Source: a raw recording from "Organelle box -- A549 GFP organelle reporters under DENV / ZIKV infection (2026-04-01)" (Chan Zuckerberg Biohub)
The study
Live human lung adenocarcinoma cells (A549), each well carrying one GFP-tagged organelle marker (SEC61B, TOMM20, EEA1 or CLTA), were imaged in 3D on a spinning-disk confocal every 6 h, uninfected or infected with Dengue or Zika virus.

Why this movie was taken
It is one of 17 uninfected control fields with the CLTA marker (wells D1 and D2; this is D1), for comparison with the infected wells. It was not chosen for any event. Left: GFP-tagged CLTA, a marker for clathrin-coated vesicles, as a maximum projection that may not span the cells' whole depth; gamma 0.7, fixed contrast, and the brightest parts can saturate. Right: label-free phase of the same field, one plane, reconstructed from brightfield. The predicted nucleus and membrane channels are not shown. Four frames, at 0, 6, 12 and 18 h after the first; filming began a few hours after virus was added to the infected wells. 0.352 µm per pixel. Cells can move, divide or detach unseen between frames, so following single cells is uncertain. Bleaching, drift and focus are uncorrected, and fields of one well may overlap.

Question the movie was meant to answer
Without virus, how are the CLTA signal and the cells' shape, number and arrangement distributed in this field, and does any of this change over 18 h?

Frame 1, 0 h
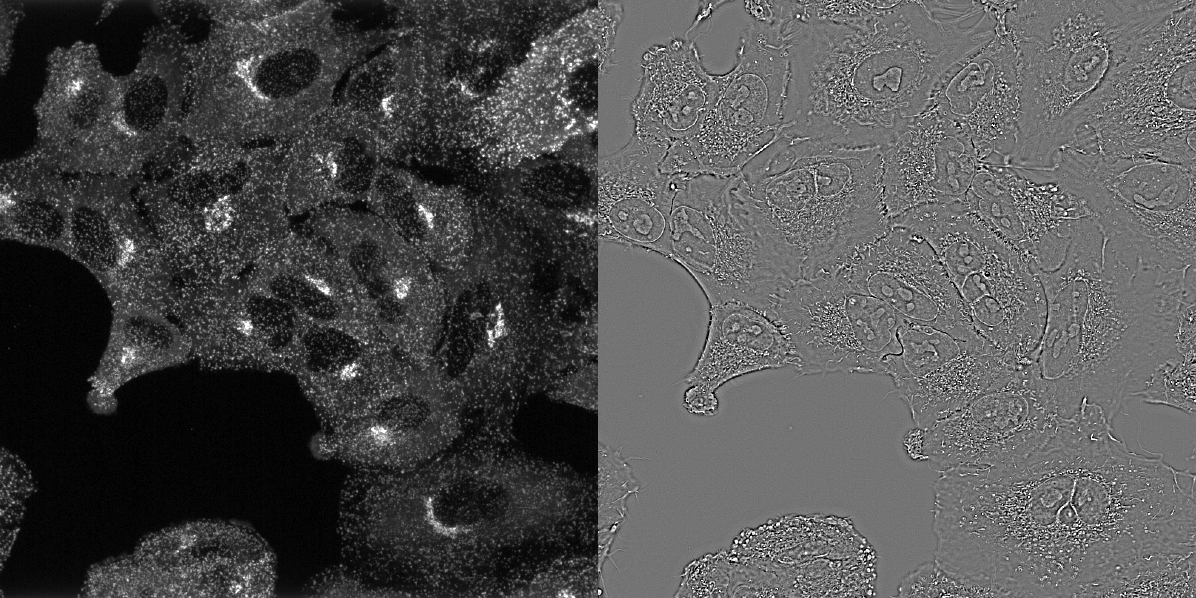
Clathrin trafficking in these uninfected A549 cells looks like an intact two-site system. CLTA is clathrin light chain A, which binds heavy chains in the three-legged triskelions that polymerise into coats. From other work, coats at the plasma membrane pinch off receptor-loaded vesicles, while coats on the trans-Golgi network and endosomes sort cargo to lysosomes. Zika enters by the plasma-membrane route (PMC6500006, PMC7069030) and dengue often does, though not in every strain and cell type (PMC4607419), so these cells set the baseline for infected wells.

Both pools are visible: hundreds of CLTA puncta dot each cell, probably mostly surface pits and vesicles, and most cells have one compact, bright cluster or crescent beside the nucleus, where the trans-Golgi and nearby endosomes would lie. The fainter haze between puncta is probably unassembled clathrin. Nuclei exclude it, and the puncta over them probably lie above or below in the projection. One cell in the upper right carries much denser, brighter signal, perhaps from higher expression.

The cells form a spread, mostly joined epithelial sheet of roughly twenty, bordering open substrate that takes up about a quarter of the field. Its concave free edges suggest tension between anchored points, and two border cells end in rounded, CLTA-containing knobs, possibly blebs or retracting tips. Phase shows mostly flat cells with clear nucleoli, some grooved nuclei, and no obvious mitotic rounding. A separate island below is the exception: it is a compact mound with a thick, beaded edge, probably incompletely spread.

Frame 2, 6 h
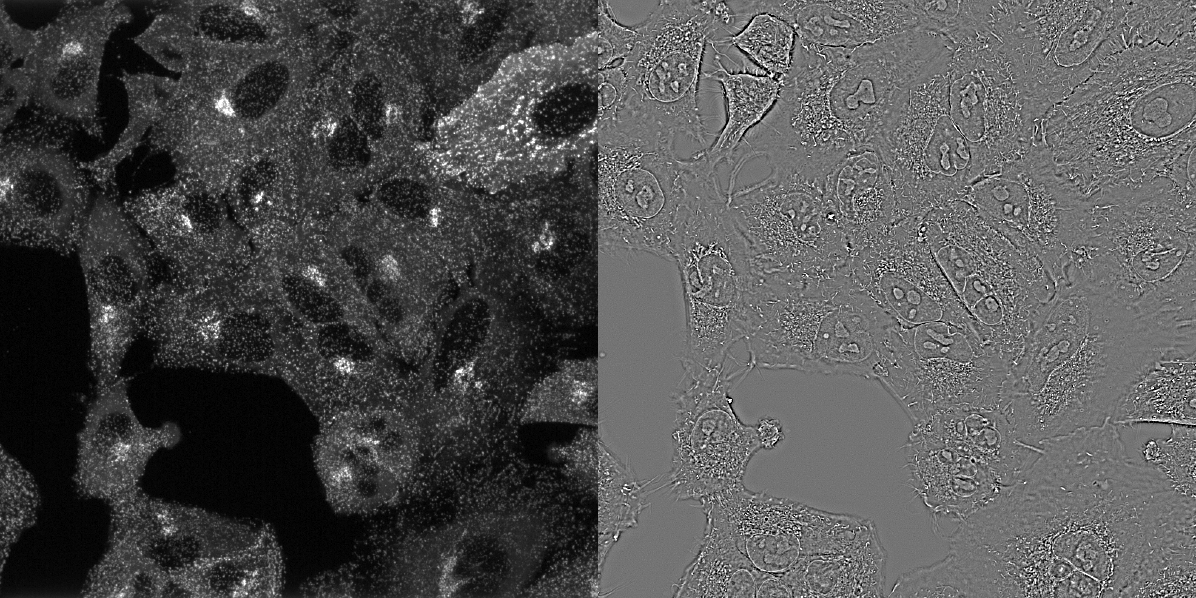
Over these 6 h the sheet reorganised while its clathrin system kept the same layout. On the left, cells now form a narrow bridge from the sheet to the lower island, which has spread from a compact, beaded mound into flatter cells. Probably the border cell crawled down to meet it, pulling out the thin neck above, though its identity is uncertain. The bridge cell bears a knob on a short stalk, pointing in a different direction from the one at 0 h, so it may be the same knob or a new one. The knob on the other border cell is gone, while a cell at the right-hand gap now shows one. Such knobs therefore seem to come and go at free tips. In other cells an ordinary bleb retracts within 1–2 min (PMC4632591); stalked, granular, CLTA-containing knobs fit retracting tips better.

Where the other border cell stood, a compact, rounded group holds several nuclear profiles and more than one CLTA cluster. Daughters respreading after division would fit, but so would crowding or a multilobed nucleus. In the upper left, cells have covered much of the formerly open corner, but a new gap has opened behind them. Two compact, angular, thick-edged cells border it, with fine fibres crossing the gap, as expected when cells retract from former contacts. They meet at a point, so a recently divided pair is also possible. Neither shows a clear CLTA cluster.

Most other cells keep surface puncta and a juxtanuclear cluster. The bright cell, now further in view, remains bright, supporting a stable expression difference.

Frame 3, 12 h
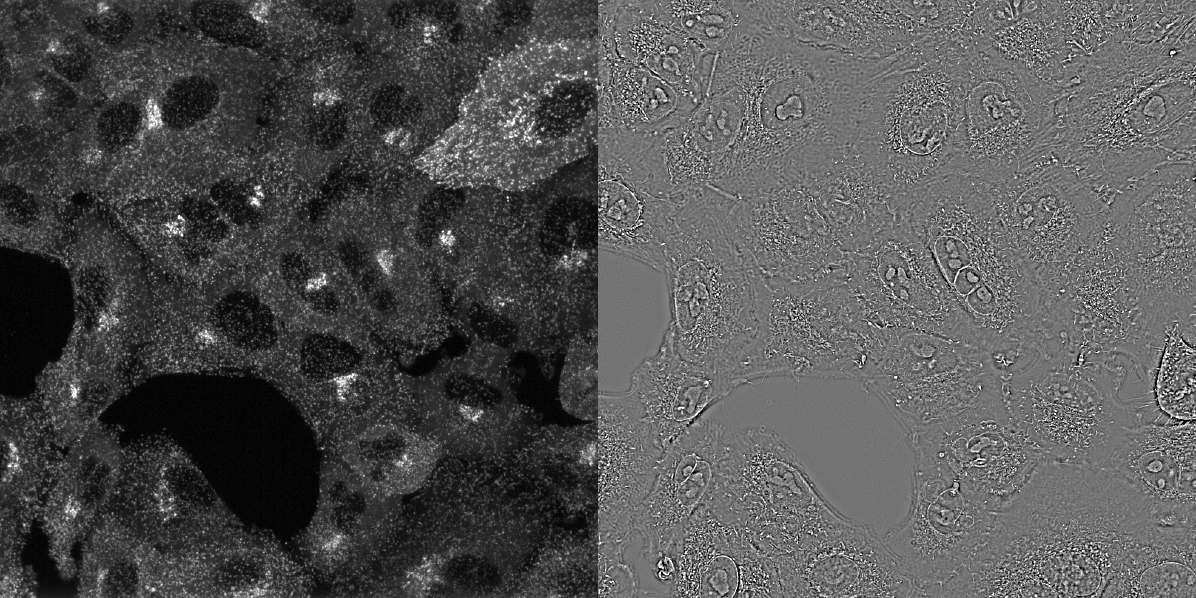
The sheet is now closing its open substrate, as cells spread and migrate into it: bare area has roughly halved, from about 19% to 10% of the field. The narrow bridge has become a broad belt of cells, and those below have advanced along a puncta-rich margin, leaving a left-hand space, an almost enclosed central space and a small pocket at the lower left. The smooth, concave free edges would fit contractile actin cables, with crawling fronts also contributing. No knob projects into the central space now, but a cell of the belt sends a process into the lower-left pocket that ends in a similar granular, CLTA-containing knob. Knob-tipped processes thus persist in this field, whether or not it is the same cell.

In the upper left, flatter cells fill the former gap, and a cell recognisable by its nucleolus has moved about 25 µm toward it, more than a nuclear width, while neighbours barely moved. The angular cells' retraction was therefore probably reversible, though their identity is uncertain. The compact group now looks like two separate cells, which weakens the multilobed-nucleus idea but does not prove division. On the right, small gaps have opened or widened near a compact, thick-edged cell, suggesting local retraction.

Most cells keep surface puncta and a juxtanuclear cluster, so coat assembly apparently persists through this remodelling. The bright cell remains distinct, and its puncta have become somewhat denser beside the nucleus.

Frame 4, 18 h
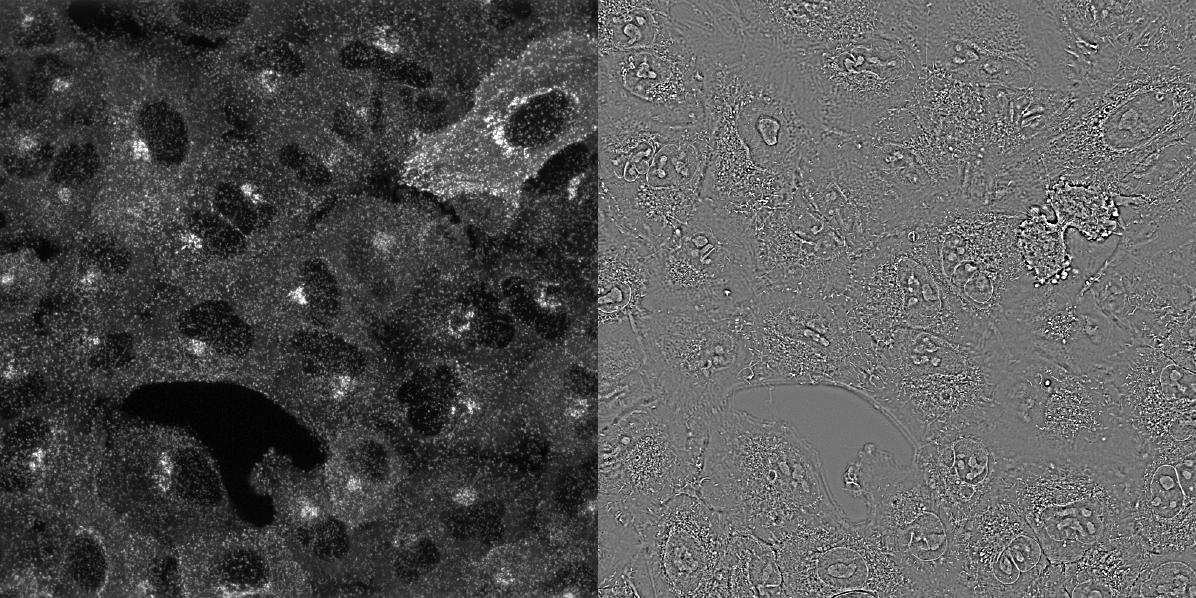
The sheet is nearly confluent, with only about 4% of the field still dark in CLTA: cells have covered the left opening and the small right-hand gaps, so the earlier retraction there was local or temporary. The central space has shrunk by about two fifths, from roughly 2,560 to 1,490 µm². The convex front of the lower cell advanced by up to 10 µm while its nucleus stayed back, and a lobed, puncta-containing protrusion with a granular knob reached in from the lower right. The smooth, concave upper margin moved only about 3 µm. In other epithelia crawling prevails at convex edges and cable contraction at concave ones (PMC12527913), so crawling probably does most of the closing here; tension may simply hold the upper edge smooth.

Below the bright cell, phase shows a new, coarsely granular two-lobed body with a beaded rim. It carries ordinary CLTA puncta, and the outline of one lobe is matched by a CLTA-lit lobe beside darker clefts, so at least part of it is probably a cell within the imaged layer. Neither lobe shows a bright cluster. A cell with a clear nucleus stood here at 12 h and is no longer recognisable, so it may have retracted, as the beaded mound and angular cells seen earlier had. Early death, or a late division with a ragged texture, remains possible.

Most cells keep surface puncta and a juxtanuclear cluster. The bright cell now concentrates CLTA in a collar around part of its nucleus, probably from rearranged trans-Golgi or endosomal membranes, though focal depth could contribute. This uninfected baseline therefore includes changing crowding and occasional strongly retracted or abnormal cells, with a largely stable clathrin layout.

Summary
These A549 cells maintain clathrin coats at two sites while reorganising their epithelial sheet. CLTA fills each cell with puncta, probably mostly surface pits and vesicles, and concentrates beside most nuclei, where trans-Golgi and endosomal membranes would lie. From other work, these coats support endocytosis and cargo sorting, and both patterns persist at every time point.

At 0 h, roughly twenty cells form a mostly joined sheet beside open substrate and a compact island. By 6 h, a narrow cellular bridge joins it to the island, which has flattened, while two compact angular cells border a new gap in the upper left. By 12 h, the bridge is a broad belt and the gap is filled, although small spaces have opened or widened on the right. By 18 h, the sheet is nearly confluent around one shrinking central space. Migration and spreading drive much of this closure, probably helped by unseen divisions. Rounded knobs appear on free tips at every time point. One bright cell keeps its stronger CLTA signal throughout. At 18 h a granular two-lobed body with ordinary CLTA appears, probably one or two retracted cells, possibly dying.

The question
The movie answers partly. All four frames show the uninfected distribution clearly: dispersed puncta, nuclei that exclude the haze, one compact juxtanuclear cluster in most cells, and one exceptionally bright cell. This layout is largely stable, apart from that cell's perinuclear collar, which is clear at 18 h after a looser gathering at 12 h. Puncta per cell area fall only about 5% and mean CLTA signal within cells changes little, but spot contrast declines by about 15%, and it also falls in three other uninfected fields. Focus, flatter cells or some bleaching could explain this; it need not mean fewer coats.

Cell arrangement changes plainly: bare area falls from about 24% of the field to 19%, 10% and 4%. Nuclear profiles rise from roughly 25 to about 40, more than the gain in covered area, so the sheet becomes more crowded as well as broader; division and migration into view cannot be separated. Individual shapes vary, with narrowing, retraction and spreading. Six-hour intervals hide vesicle dynamics, and one field cannot represent all controls.

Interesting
1. The central space closes unequally from 12 to 18 h: the convex front of the lower cell advances up to 10 µm and a protrusion enters, while the smooth, concave upper margin moves only about 3 µm. Crawling may dominate, with a tense actin edge holding the other side (moderate confidence). Minute-scale actin and myosin imaging, with Arp2/3 or myosin inhibition, could test this.

2. One central cell appears to contain two closely apposed nuclear profiles from 0 to 12 h, beside a single CLTA cluster; a similar pair remains at 18 h. It could be binucleate after failed cytokinesis, or have one lobed nucleus, sharing one Golgi region (low to moderate confidence, since identity and boundaries are uncertain). DNA, membrane and Golgi labels in 3D would distinguish these.

3. The bright cell's dense puncta partly gather into a perinuclear collar by 18 h, while its average signal hardly changes. High CLTA expression may load more coats or alter membrane organisation, or the cell may simply have rearranged its Golgi (low confidence). Trans-Golgi and endosome markers, expression-matched cells and transferrin uptake would test whether trafficking differs.

